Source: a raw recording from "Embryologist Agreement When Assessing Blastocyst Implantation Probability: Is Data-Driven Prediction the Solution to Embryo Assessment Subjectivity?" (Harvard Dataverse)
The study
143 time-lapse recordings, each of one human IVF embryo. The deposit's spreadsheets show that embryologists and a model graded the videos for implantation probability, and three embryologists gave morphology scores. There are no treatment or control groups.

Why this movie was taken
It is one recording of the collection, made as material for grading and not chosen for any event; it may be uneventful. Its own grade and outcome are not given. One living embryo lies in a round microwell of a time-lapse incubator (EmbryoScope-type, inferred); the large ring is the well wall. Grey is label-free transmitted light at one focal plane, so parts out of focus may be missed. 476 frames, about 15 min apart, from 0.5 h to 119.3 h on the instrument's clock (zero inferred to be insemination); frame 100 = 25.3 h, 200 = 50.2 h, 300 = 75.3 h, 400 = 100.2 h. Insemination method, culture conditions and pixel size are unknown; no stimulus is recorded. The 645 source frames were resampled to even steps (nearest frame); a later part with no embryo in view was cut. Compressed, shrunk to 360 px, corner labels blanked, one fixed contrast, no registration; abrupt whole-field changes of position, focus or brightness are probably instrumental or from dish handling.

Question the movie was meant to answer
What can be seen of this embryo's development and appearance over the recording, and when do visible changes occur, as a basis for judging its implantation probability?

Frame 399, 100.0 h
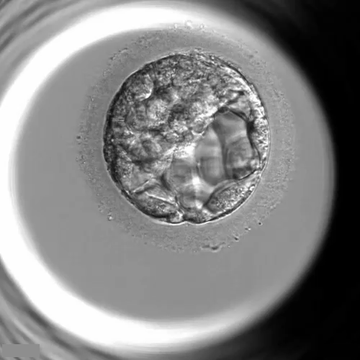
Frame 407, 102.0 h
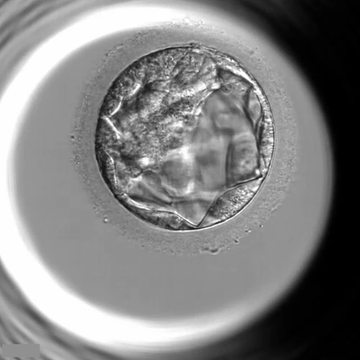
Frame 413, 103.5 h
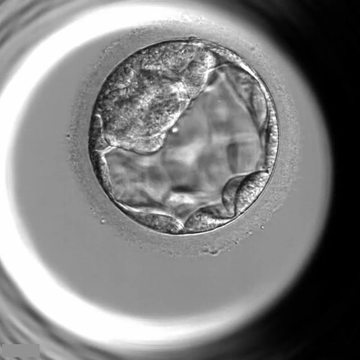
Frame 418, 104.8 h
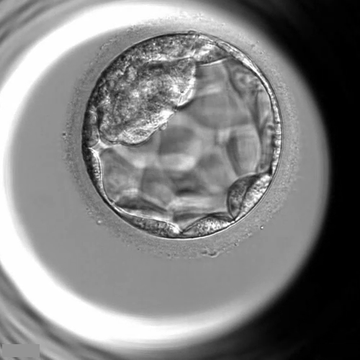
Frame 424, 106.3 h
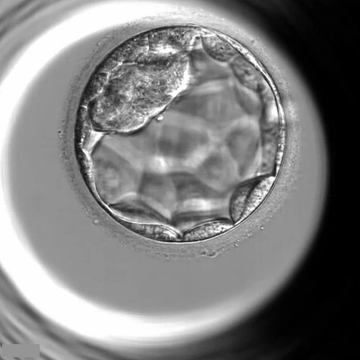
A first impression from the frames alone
The zona thins more than stretching alone seems to explain. Seen: one particle marks the outer zona surface from about 100 h to the end. My rough contact-sheet estimate is that the particle-to-wall distance falls about five- to six-fold from 100 to 119 h, while the embryo's radius rises by roughly half. Established: a spherical shell of constant volume thins only in proportion to its area. With that assumption the thickness fits at about 102 h, is somewhat too small by 106-108 h, and is about a third to a half of prediction by 115-119 h. Some deficit seems to remain when the embryo shrinks at 109.0 h. Inference: the zona may lose water, be softened or digested by embryonic proteases, or thin locally as a step toward hatching. The notes treat thinning as elastic stretch only. The estimates are coarse and come from one side.

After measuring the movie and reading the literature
Embryo's shell thins beyond stretch, partly reversibly
As this human embryo swells, its surrounding shell keeps a constant apparent volume at first, then thins more than stretching explains, and about half to two-thirds of the expected recovery is seen within 45 minutes when the embryo briefly contracts once; why it does so was not tested.

The zona pellucida is the glycoprotein shell a human blastocyst stretches before hatching. The first reader, using one particle, proposed that it thins more than stretching at constant volume allows. I fitted the embryo wall in each frame and followed the shell's outer textured edge along the lower and left half of the rim.

What could not be tested comes first: one focal plane cannot give true volume, no z-stack or water measurement exists, and only one contraction was analysed.

The effect is present but smaller than estimated. From 99 to 103.75 h the inner radius grows from 82.5 to 96.5 px while apparent shell volume stays at 922 +/- 8 thousand px3, showing that the same measurement can find constant volume. It then falls to 667 thousand at 108.5 h and 560 thousand at 112.75 h, about 40% lost. Thickness falls from 31.2 to 12.2 px where constant volume predicts 19.1; 2 px edge errors do not remove this. Measured sectors thin broadly alike. Frames after about 114 h are not used.

At the contraction of 108.5-109 h, thickness rises from 15.5 to 20.7 px. Volume regains 44%, then 67%, of what the first expansion had at that radius, so 7-13% is still missing. During re-expansion the curve rejoins the first within about 1 px. This argues against permanent digestion as the main cause, but rests on one event.

My preferred explanation, inferred, is a porous gel that gives up water under tension and takes it back. The main rival is projection: if the wall is seen at the equator but the outer surface off it, apparent volume also falls reversibly. That needs an offset of 36-43 px, more than I expect, and the outer edge did not blur by 112.75 h; but wall sharpness and one particle's contrast did fall. Some of the granular outer layer may be corona matrix.

Across four movies, excess thinning is clear in two (main, TEJW_213), weaker in HKHG_427 and undecided in UXSC_286, whose late part fits constant volume. TEJW_213 lacks the long flat phase.

The nearest paper opened, PMC11595650, reports zona thinning with expansion; its means, recalculated, imply shell volume falling to about 0.71. PMC7979617 reports fluid loss from compressed oocyte zona, although its model predicts volume gain in equibiaxial stretch. Inverse poroelasticity is known in collagenous membranes (PMC5714996, abstract). What remains new is the volume-stretch curve within one embryo and its partial reversal; the source paper could not be read.

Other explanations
1. Projection or focus (about 27%). It could have produced the result: if the wall is a silhouette at the equator but the outer surface is seen off it, apparent volume falls, reversibly. FOR: wall sharpness falls 77.7 (frame 408) to 49.4 (450) and 29.8 (474), texture peak 11.0 to 8.1 by 450, and contrast of the 135 deg particle 118 to 44 by 450. AGAINST: it needs a plane offset of 36 px at 433 and 43 px at 450, while the embryo's rise would give roughly 15-20 px (inference, resting on the floor); the outer edge sharpened, width 3.5 to 2.25 px at 450; the 182 deg particle kept its contrast (69 to 102). If both edges lie in one section, Rout^2-Rin^2 does not depend on offset; from a check radii it falls to 0.49 by frame 450 where constant volume gives 0.78. Not excluded without a z-stack.

2. Protease digestion or other permanent loss (about 12% as main cause). FOR: 7-13% missing just after contraction. AGAINST: the deficit at equal radius vanishes by frames 439-440. A slow loss after 112 h is not excluded.

3. Loose outer corona matrix counted as zona (about 11%). The rim has a smoother inner and a granular outer layer. Particles keep their angles and move with the shell, so the layer is attached but may not all be zona.

4. Local thinning as a hatching step: not seen in the half rim measured; the side near the well wall was not measured.

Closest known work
Nearest opened: PMC11595650, 2184 human blastocysts; euploid zona thickness falls 16.2 to 12.6 to 7.1 um while embryo area rises 13,249 to 16,922 to 25,058 um2. Same: thinning with expansion. Different: in the parts read, no volume test and no recovery on contraction. My calculation from its group means gives shell volume 1.00, 0.92, 0.71 (aneuploid 1.00, 0.93, 0.75), so excess thinning seems latent there; its areas and thicknesses do not agree with each other (thickness is a largest distance) and t-biopsy may include hatching embryos.
PMC7979617 (opened): oocyte zona loses volume by fluid outflow under compression and indentation, partly recovering. Same: compressible zona. Different: external load on oocytes; its equibiaxial model predicts net volume gain.
PMC5714996 (abstract only): collagenous membranes lose volume under tension. Same mechanism proposed; different tissue.
PMC12985992 (opened): human zona thinning sampled every 24 h predicts hatching; no volume test in passages read.
PMC7443135 (opened): oocyte zona modelled as compressible hyperelastic; aspiration insensitive to the volume term.
Left as new: a within-embryo curve of apparent shell volume against stretch, with one partly reversed contraction.

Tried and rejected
First fit script gave no output, replaced by a check. Wall fit after frame 457 jumps between two lines, so those frames and the small late contractions in them are not used. Particle picker failed at 182 deg for frames 456-469. HKHG_427 outer edge lost past 96 px; UXSC_286 wall fit unstable early and constant-volume-like late. Digestion as sole cause disfavoured. Local thinning not seen in half the rim. Focus or projection weakened but not excluded. My earlier wording that most of the lost volume returns was wrong: 120k of the 255k lost returns by frame 436, 67% of what the radius would allow. Pixel size unknown, so movies are given in pixels.

